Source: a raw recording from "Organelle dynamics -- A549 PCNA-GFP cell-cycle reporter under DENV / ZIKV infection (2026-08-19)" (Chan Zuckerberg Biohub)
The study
A549 human lung adenocarcinoma cells, endogenously tagged with PCNA-GFP and seeded at 70,000 per well, were filmed uninfected (B2) or with Dengue (B3) or Zika virus (B4) at MOI 5, in 3D on the mantis label-free and light-sheet microscope. The collection has 25 fields per condition.

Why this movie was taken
It is one uninfected control field, not chosen for what it shows, so it may be uneventful. Left: fluorescence, white = PCNA, a reporter of DNA replication foci (S phase). Right: label-free phase of the same field, one plane. There are 67 frames, 30 min apart, from 5 to 38 h after the other wells were infected; 0.227 µm per pixel. No virus was added here, and no channel reports infection. Fluorescence is a projection that may not span the cells' whole depth, reduced in size and shown at gamma 0.55 with fixed contrast; the brightest parts can saturate. Bleaching, drift and focus are uncorrected. Fields of one well can overlap, so they are not independent replicates. The virtual-stain channels are not shown.

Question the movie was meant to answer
Without virus, how do the PCNA signal, its pattern in nuclei, and the cells' shape, division and number behave over this period, as a baseline for the infected wells?

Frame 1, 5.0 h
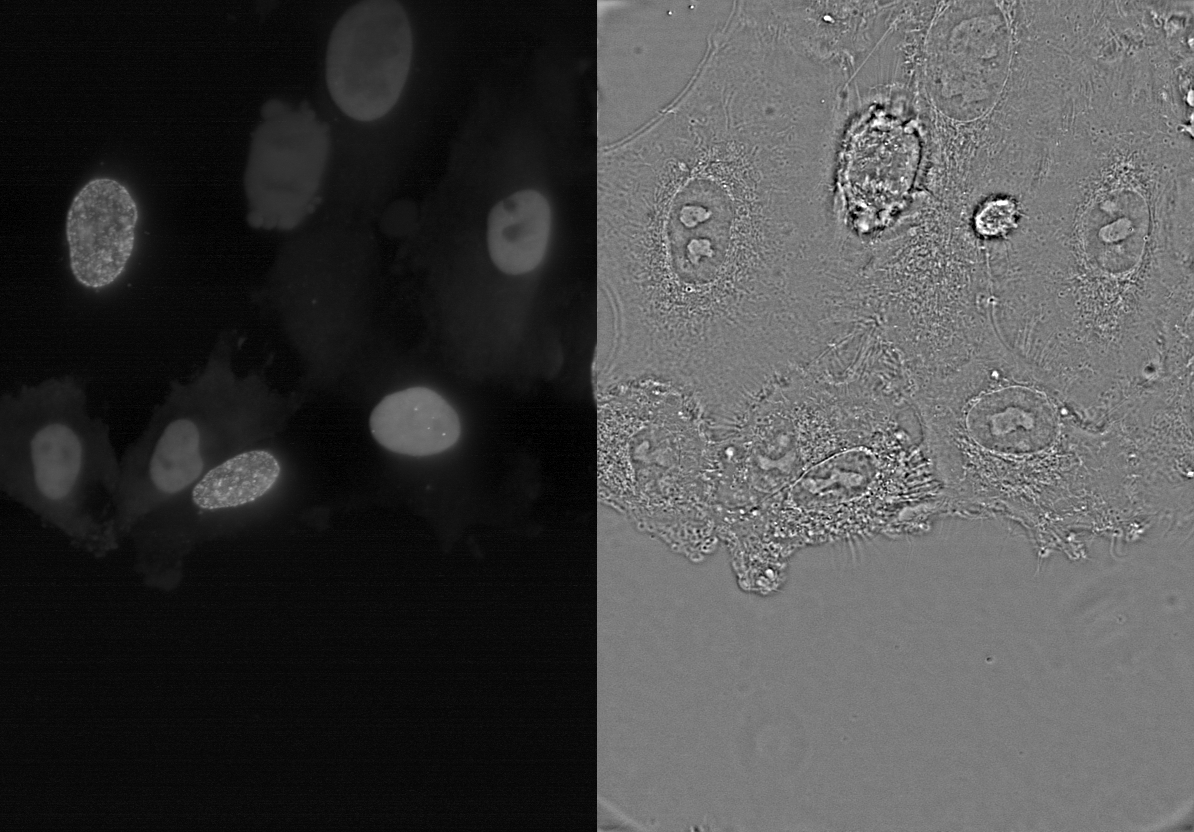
These are A549 lung adenocarcinoma cells, flat and epithelial, forming a loose sheet whose ruffled, spiky margin borders empty substrate. PCNA is the sliding clamp that holds DNA polymerases on the template. Free PCNA fills the nucleus evenly in G1 and G2; during S phase, clamps loaded at active replication sites gather into foci, which in other mammalian cells shift from many fine spots to patches at the nuclear rim and nucleoli, then to a few large ones. The tagged protein therefore reports cell-cycle position, and this uninfected field shows how an undisturbed, unsynchronised population cycles.

The cells are indeed out of step. Two nuclei are replicating DNA, densely speckled with PCNA and, in the upper-left one, foci along the rim, which suggests mid S phase. A bright, smooth nucleus near the margin keeps only a few sharp dots, probably the last replication sites before G2, although later frames must test this. Several dimmer, even nuclei, some with dark nucleolar gaps, fit G1 or another non-replicating state. One elongated, refractile cell is dividing: PCNA fills its body because the nuclear envelope is down, but is excluded from two bands near opposite ends, which are probably the separating chromosome sets of late anaphase. Its blebbed poles fit this stage and need not mean dying. A smaller refractile body nearby is probably a dead cell or fragment.

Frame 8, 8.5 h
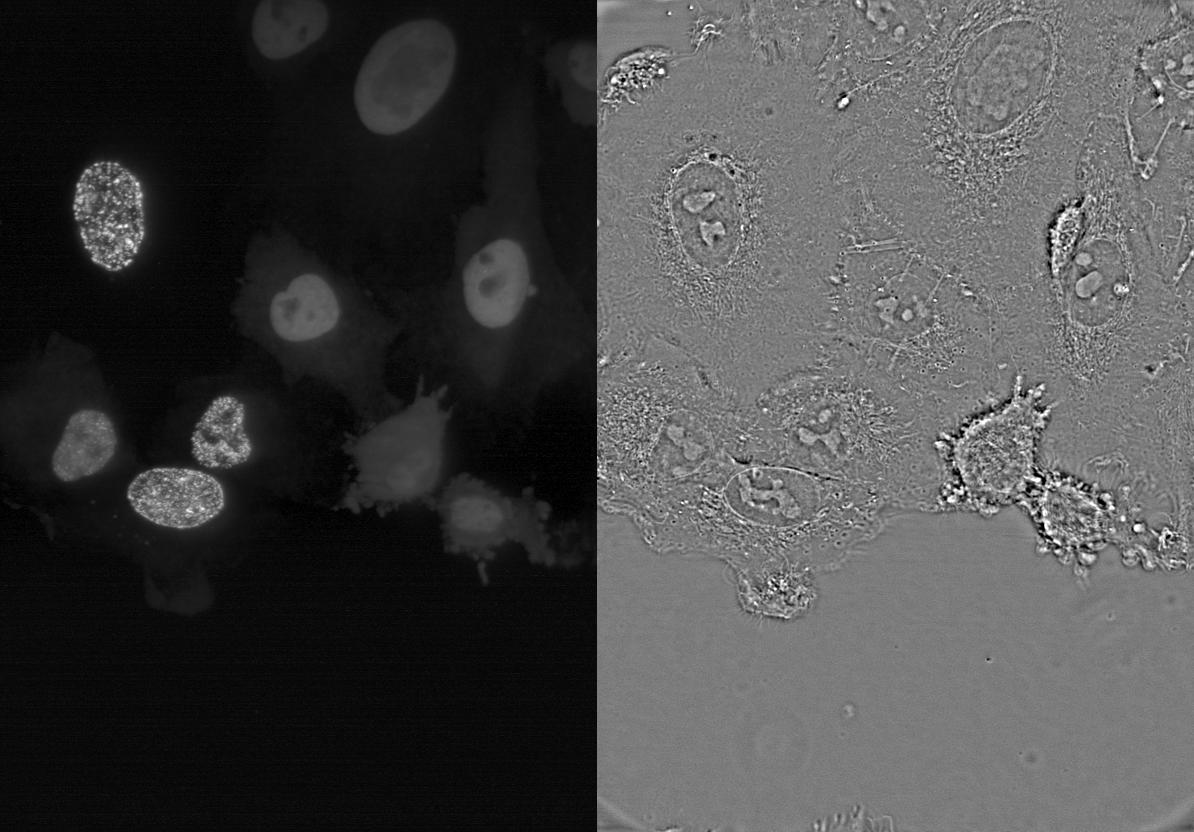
The population is cycling briskly, with two divisions and two entries into S phase in 3.5 h. The elongated anaphase cell had become two daughters by 5.5 h, their re-forming nuclei gathering PCNA back from the cytoplasm, and the lower one then migrated away. The bright nucleus near the margin lost its last dots by 6.0 h, and its cell was round with PCNA dispersed at 7.5 h and split by 8.0 h. Its blebbing, spiky daughters are now re-spreading. This supports late S or G2, though the gap to mitosis is short if those dots marked replication. A third, blebbed cell that came in at the upper-right edge by 6.0 h with PCNA throughout its body had an intact nucleus by 7.0 h, so it is probably a daughter of a division just outside the field.

At the lower left, one smooth nucleus became speckled around 7.0 h and coarsened within an hour, while its neighbour is only now turning finely granular. Clamps are probably loading as origins fire. The upper-left nucleus's foci have become brighter and more distinct against a darker background, so free PCNA is being drawn into fewer sites and the nucleus is probably moving from mid toward late S.

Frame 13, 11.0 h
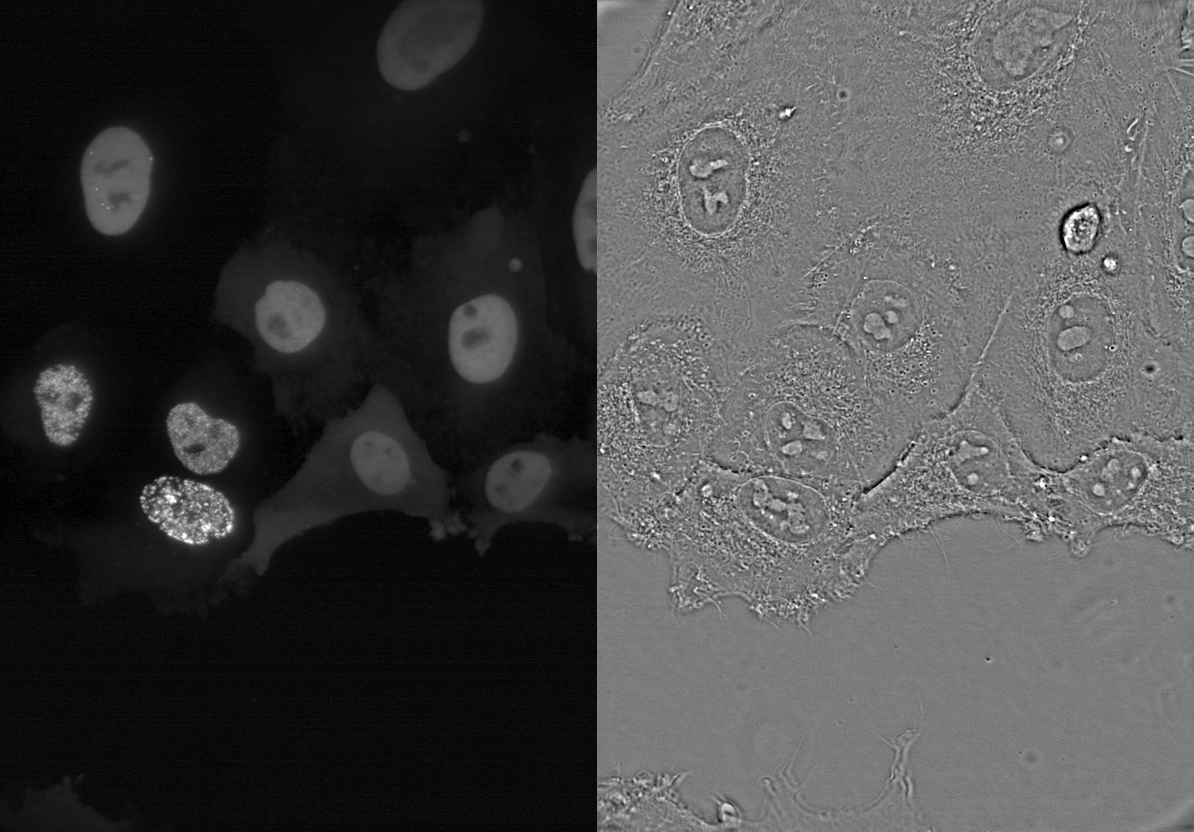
One cell has finished replicating its genome. In the upper-left nucleus, PCNA foci became fewer, larger and brighter through 9.5 h, then most vanished by 10.0 h, leaving an even pool with small dots along the rim and beside the nucleoli. These dots have since dwindled to a few, so clamps are probably being unloaded as the last late-replicating chromatin is copied. This resembles the marginal nucleus at 5.0 h and supports calling its dots the end of S.

The other cells remain staggered. The lower-left nucleus became clearly speckled by 9.0 h, confirming S entry, while its bean-shaped neighbour has turned from coarse clumps to finer, denser foci, so its early replication sites have spread through the nucleus. The oval nucleus below them has gained large bright clumps and rim foci, much as the upper-left nucleus did shortly before it finished, so it is probably nearing late S. The newest daughters have flattened and regained nuclear PCNA and nucleoli; their dim, even signal fits G1. No new division is visible.

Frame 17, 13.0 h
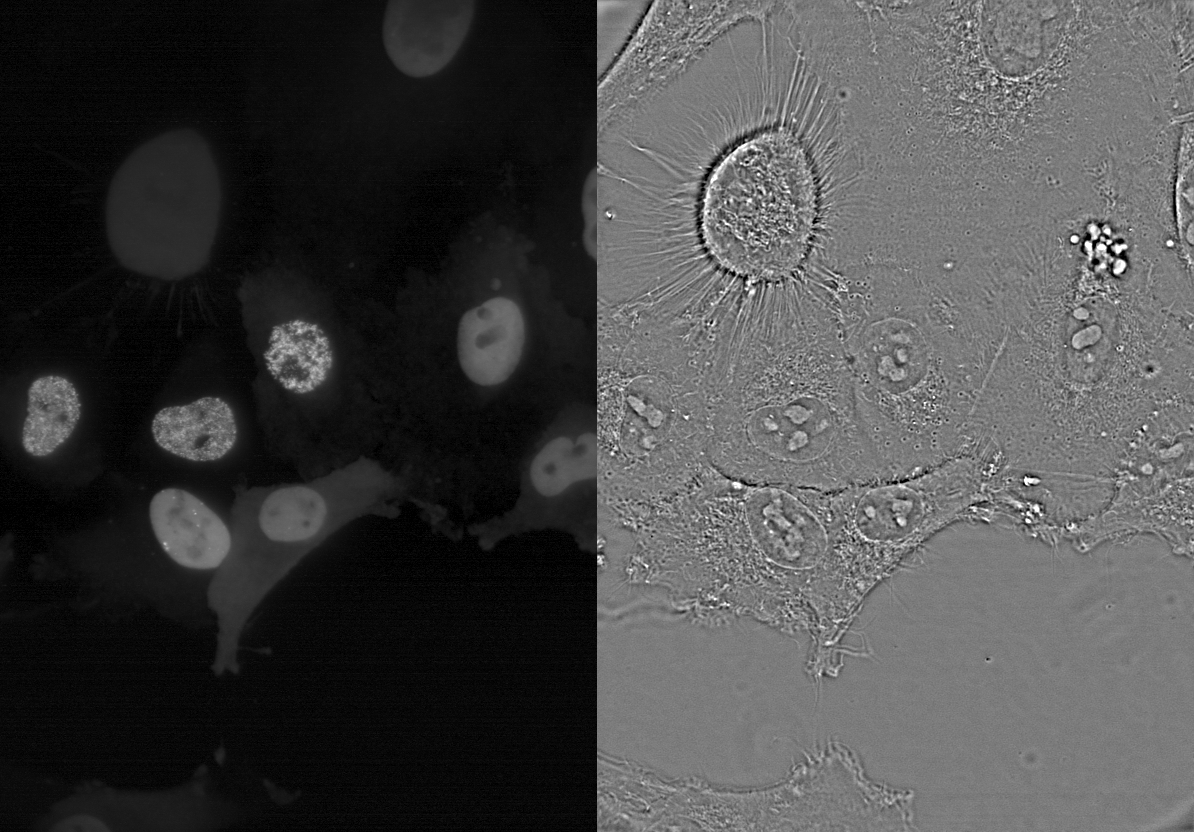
The upper-left cell has entered mitosis, about three hours after losing most of its replication foci. Its last PCNA dots faded around 12.0 h and its nucleus was smooth at 12.5 h. By 13.0 h the cell had rounded on retraction fibres, with PCNA diluted through the cytoplasm, so its nuclear envelope has broken down. Since the dots faded only about an hour before rounding, and in the marginal cell about an hour and a half before, they probably persisted into G2, as late-unloading clamps, repair sites or a little remaining synthesis; other human cells under mild replication stress keep replicating DNA through G2 [PMC9226383].

The oval nucleus has also finished bulk replication: its foci grew fewer and larger, were patchy by 12.5 h, and had nearly all gone by 13.0 h. The central nucleus entered S, faintly granular at 11.5 h and densely speckled by 12.0 h. It belongs to the lower daughter of the cell that was dividing at 5.0 h, so its G1 lasted only about six and a half hours. The two lower-left nuclei continue replicating.

The marginal cell's two daughters, still G1-like, have moved apart, drawing out thin tethers with a bright knot between them, perhaps the remnant of their intercellular bridge. The refractile body broke into vesicles, which supports a dying cell.

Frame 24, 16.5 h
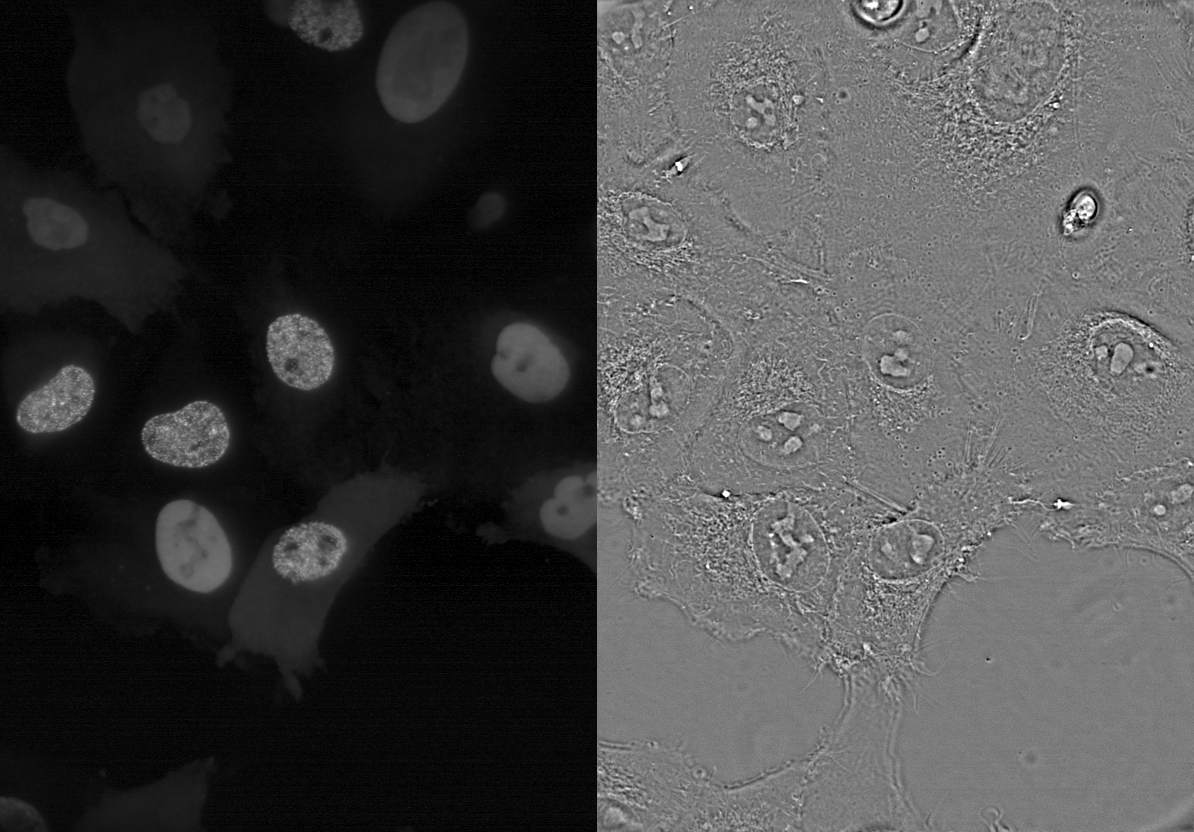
The upper-left division is complete, and both daughters are in early interphase. They were blebbing apart by 13.5 h and had flattened by 14.0 h, when PCNA was already faintly concentrating in their re-forming nuclei; it has accumulated there slowly since. The nuclei remain dim and even, with nucleoli re-formed, which fits G1.

The elongated marginal cell has started S phase: its even nucleus gained a few dots by 14.0 h and was densely speckled by 15.0 h. Born at about 8.0 h, it spent only about six hours in G1. Its sister, now at the right margin, still has an even nucleus, so the two are already out of step. The central nucleus, coarsely clumped at 13.0 h, now carries finer, more evenly packed foci. Early replication here may begin in clustered domains and spread as more origins fire, so coarse foci alone do not mean late S. The two lower-left nuclei are still replicating.

The oval nucleus has become almost smooth but has not rounded in 3.5 h, so it is probably in G2. Below it, the cell across the gap has pushed a protrusion up to the sheet's margin. The dying body has condensed into a compact remnant.

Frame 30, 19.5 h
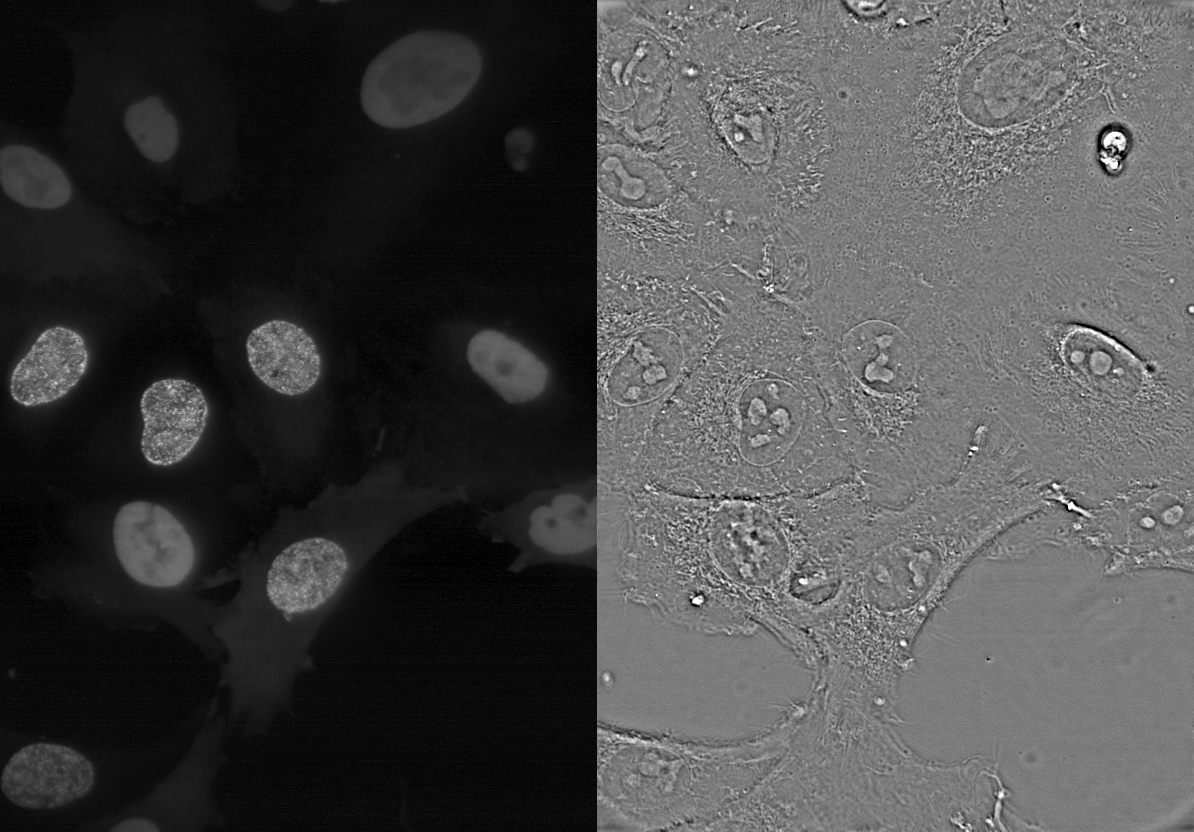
The two lower-left cells are moving from early into mid S phase, roughly ten hours or more after they began replicating. Their PCNA foci now line the nuclear edge, most sharply in the bean-shaped nucleus from 18.5 h, and brighter spots stand out inside. Clamps are probably shifting to later-replicating chromatin at the lamina and around nucleoli. The central and elongated marginal cells, which started later, still have foci throughout the nucleus without such a rim, so the stagger persists.

The oval nucleus has stayed smooth for over six hours since losing most of its foci, still consistent with G2 but already longer than the upper-left cell's three-hour gap before mitosis. Its interior now looks more mottled in phase, possibly early chromatin condensation, yet PCNA remains nuclear, so its envelope is intact.

The upper-left daughters remain even and G1-like, with slightly more nuclear PCNA. Below, a finely speckled S-phase nucleus has moved into view, and its cell layer now joins the sheet through a broader bridge. No cell divided.

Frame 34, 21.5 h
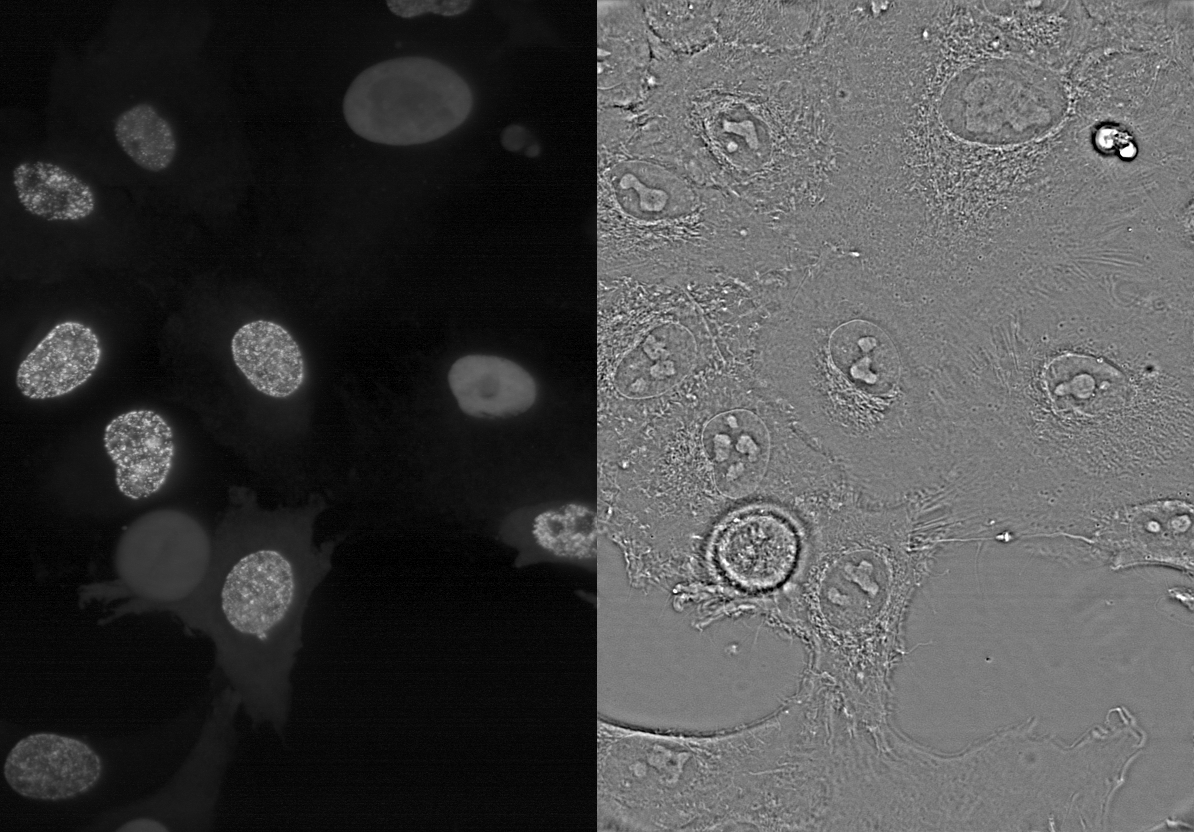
The oval nucleus's cell has entered mitosis, ending about seven hours of apparent G2. PCNA was still nuclear at 20.0 h; by 20.5 h it filled a contracting cell held by retraction fibres, so the envelope had broken down. The cell was spherical by 21.0 h. At 21.5 h PCNA is excluded from a single band across its middle, probably the chromosomes aligned at metaphase, and the cell has not yet divided. This supports reading the earlier mottling as chromatin condensation, and its gap, over twice the upper-left cell's, shows how variable G2 is here.

Three other cells have started S phase. The upper-left daughters followed within about half an hour of each other: one nucleus was speckled by 21.0 h, the other finely granular by 21.5 h. This puts their G1 near seven and a half hours. The nucleus at the right margin became patchy by 21.0 h. It is the sister of the elongated marginal cell, which started about seven hours earlier, so G1 lasted about six hours in one daughter and thirteen in the other: sisters here may enter S together or far apart. A thin thread with a bright knot still links that pair. The right-margin nucleus and the first upper-left daughter both have bright clumps, again showing coarse foci soon after entry.

The two lower-left nuclei are still replicating, with brighter, more distinct foci in the bean-shaped one. The elongated marginal cell has retracted its long protrusion.

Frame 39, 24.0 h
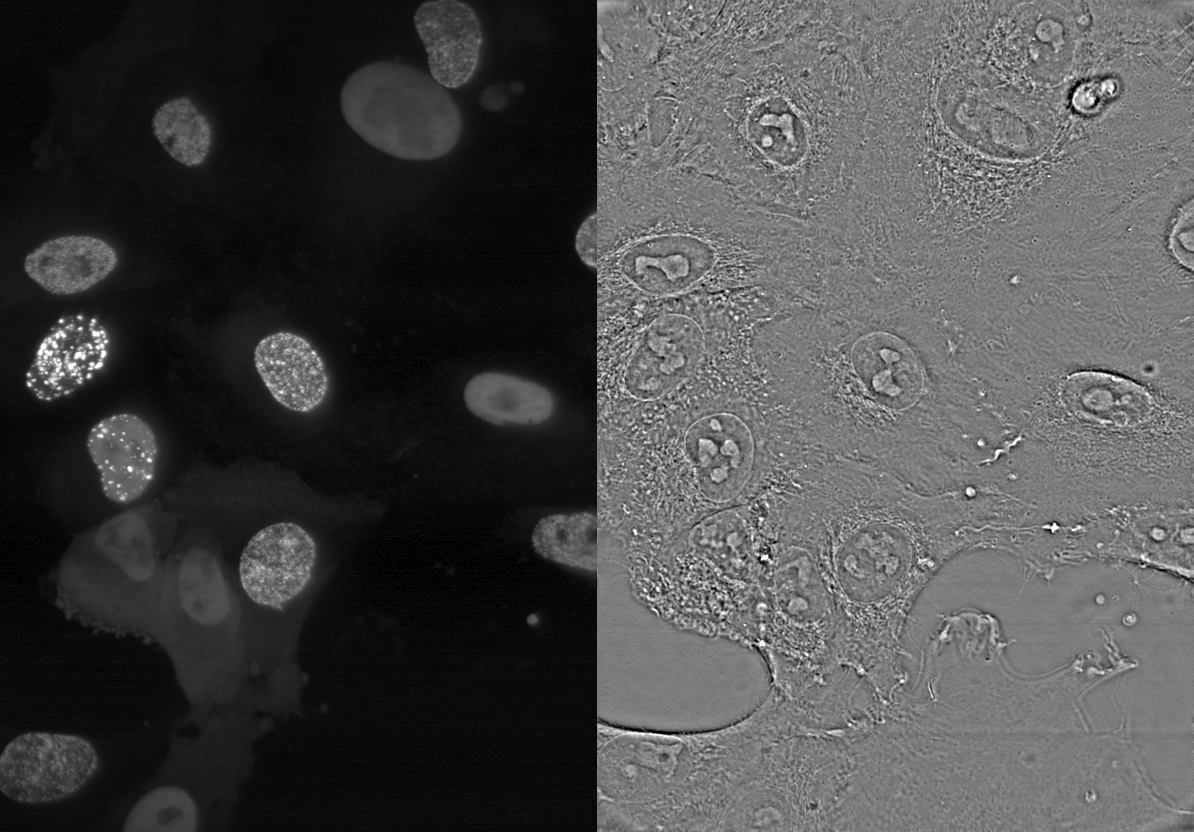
Two cells are finishing DNA replication. In both lower-left nuclei, PCNA foci became fewer, larger and brighter from about 22.5 h while the background between them darkened, as expected when clamps concentrate in late-replicating chromatin. Then, between 23.5 and 24.0 h, the bean-shaped nucleus lost most of its foci and its even pool returned, leaving scattered dots: clamps are probably being unloaded en masse. Its neighbour still has large late-S foci. The bean-shaped nucleus also entered S first, so the stagger persisted through an S phase of roughly 17 h.

The rounded cell had divided by 22.0 h. Its blebbing daughters were regaining PCNA in re-formed nuclei by 22.5–23.0 h and have since flattened, with much PCNA still cytoplasmic.

The patchy foci in the first upper-left daughter and the right-margin nucleus have become finer and more even, strengthening the coarse-to-fine pattern of early S. The central and elongated marginal cells are still replicating, without late-S clumps.

